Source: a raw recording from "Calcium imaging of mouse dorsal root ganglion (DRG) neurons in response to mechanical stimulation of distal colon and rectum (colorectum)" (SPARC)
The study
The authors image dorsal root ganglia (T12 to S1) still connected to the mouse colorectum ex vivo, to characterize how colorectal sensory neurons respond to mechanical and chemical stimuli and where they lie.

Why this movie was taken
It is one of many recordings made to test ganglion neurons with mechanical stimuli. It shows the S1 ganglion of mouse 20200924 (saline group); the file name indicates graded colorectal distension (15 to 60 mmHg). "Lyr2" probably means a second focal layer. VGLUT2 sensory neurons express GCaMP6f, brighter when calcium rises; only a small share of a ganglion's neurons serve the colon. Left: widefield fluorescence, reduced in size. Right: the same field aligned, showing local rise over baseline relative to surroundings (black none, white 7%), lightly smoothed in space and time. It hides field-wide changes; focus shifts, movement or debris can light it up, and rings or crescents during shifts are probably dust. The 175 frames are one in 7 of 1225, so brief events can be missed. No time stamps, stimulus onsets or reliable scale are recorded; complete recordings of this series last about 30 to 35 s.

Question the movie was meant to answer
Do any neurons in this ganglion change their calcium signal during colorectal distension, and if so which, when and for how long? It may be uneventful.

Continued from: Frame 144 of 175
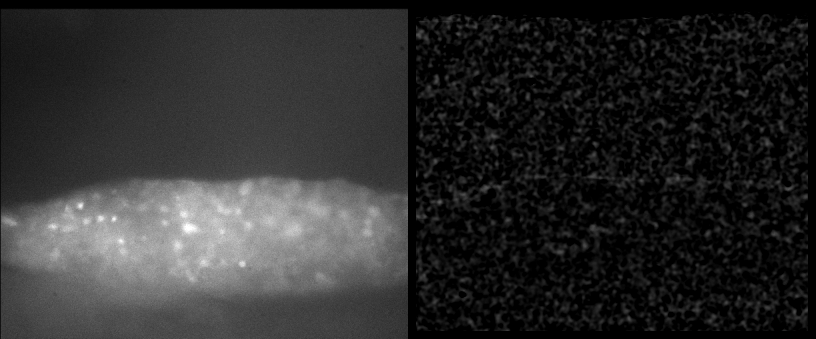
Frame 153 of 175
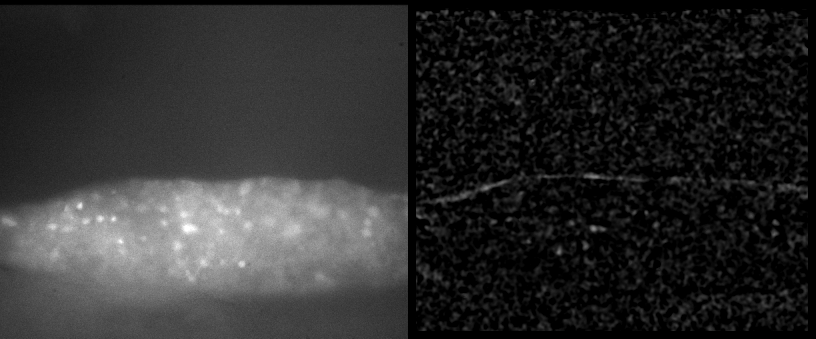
The ganglion's neurons remain quiet while the tissue makes a last small move toward its starting position. The margin becomes a sharp line, other small spots appear and the brightest central soma strengthens in the latest frames, all as the displacement shrinks further. This is the same pairing of outline and bright somata seen after the earlier releases, so recovering focus explains it better than recruitment.

One small spot in the central ganglion, a little to one side of the brightest soma, emerges within about half a second and stays at a fixed place for about a second. Low-rate spiking, with calcium entry balancing clearance, could hold such a signal. However, its own fluorescence hardly changes over this interval, it is smaller than the earlier candidates and it matches no distinct soma, so slow local refocusing is likelier.

None of the neurons that brightened during the displacements is active now. That fits afferents without a load, although two seconds is too short to exclude slow spontaneous firing.

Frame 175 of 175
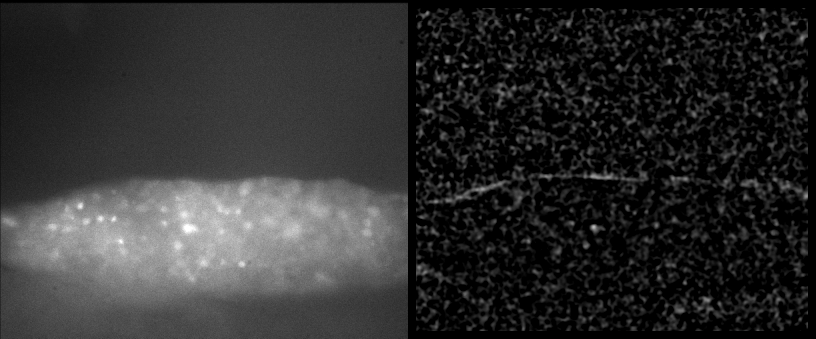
One neuron near an end of the ganglion, just inside the margin, probably fires briefly while the tissue rests almost back at its starting position. Its compact, soma-sized signal is absent at first, rises about 5% to become the strongest in the field within about 0.8 seconds, weakens over the next second or so, and is gone about two seconds after it began. A short spike burst followed by calcium clearance fits this course. The patch keeps a fixed place and the ganglion is still, so displacement or a drifting particle explains it poorly. It begins about five seconds after the last displacement ended, so it is unlikely to be a response to stretch; spontaneous firing or a neuron serving another target fits better.

The brightest central soma holds its excess alongside the margin to the end, which favours restored focus. The small spot beside it weakens into the final flicker.

The movie ends with four probable distension steps, in which a few somata brightened soon after onset, one of them strongly and only at the largest. The pressure itself is not recorded, so the assignment rests on timing and on graded displacement of the tissue.

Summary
Colorectal afferents have their somata in this ganglion. Stretch-evoked spikes that invade a soma open calcium channels and brighten GCaMP6f, and pumps then clear the calcium. Each frame spans about 0.2 s.

The ganglion's own displacement reveals the stimulus. It is pulled away and held four times, at frames 8 to 31, 40 to 64, 73 to 96 and 105 to 129, each for about five seconds, and about 1.5, 2 and 3 times farther than at first in the later steps. Between steps it partly returns for just under two seconds, and after the last it creeps back to near its start. This matches the 15, 30, 45 and 60 mmHg steps of 5 s used in this preparation (PMC6513768). The same staircase appears in two other recordings of this ganglion and in an S1 ganglion of another mouse, but not in a recording with luminal shear flow.

Around frames 9 to 16 (about 2 to 3 s), three somata become active after the first step. One near the end fires again weakly at the second, one at the edge again at the third and briefly at the fourth, and the one nearer the middle stays active across three steps and the gaps. At frame 106 a new soma fires strongly. The margin and small bright somata brighten whenever the ganglion comes back into focus, so that change is not calcium.

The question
Yes, a few neurons change their calcium in probable response to distension. The clearest is the soma of frames 106 to 130: silent at the first three steps, it rises with the fourth, peaks near 24% within a second, and adapts almost to baseline before release. The compact soma near the end fires in two bouts during the first step (up to 13%), weakly at the second (frames 49 to 54) and not later. The edge soma gives small, brief responses (4 to 5%) soon after the first, third and fourth onsets. The neuron nearer the middle is active from about frame 12 to 98 in bursts that also fill the first gap, so its link to stretch is weaker. A soma at frames 110 to 121 may be a weak response to the fourth step. Those at frames 96 to 111 and 154 to 164 peak outside the steps and are probably spontaneous or late. Pressure was not recorded, and missed frames and out-of-focus cells leave the count a minimum.

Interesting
1. The soma recruited only at the fourth step behaves like an adapting high-threshold afferent, with a threshold probably between 45 and 60 mmHg. High-threshold muscular afferents formed 45.5% of S1 colorectal afferents in earlier work (PMC6513768). It has no comparable response in the two other recordings of this ganglion, taken in other focal layers, so confidence is moderate. Repeating the ramp in this layer, with pressures in random order, would test it.

2. The compact soma near the end responds most to the gentlest step and fails at stronger ones. Another recording of the ganglion shows the same cell doing the same, with bouts in the first step and a brief second-step response, so the pattern is reproducible. It could be a low-threshold afferent that fatigues or inactivates, or one tuned to first filling. A descending pressure series, or a long rest between steps, would separate these.

3. The edge soma brightens at the third and fourth steps in two other recordings too, which supports an afferent excited by stretch onset. Its small signal probably reflects depth. Refocusing on it, with a calcium-insensitive reference dye and then lidocaine on the nerve, would show whether the signal is spikes from the gut.

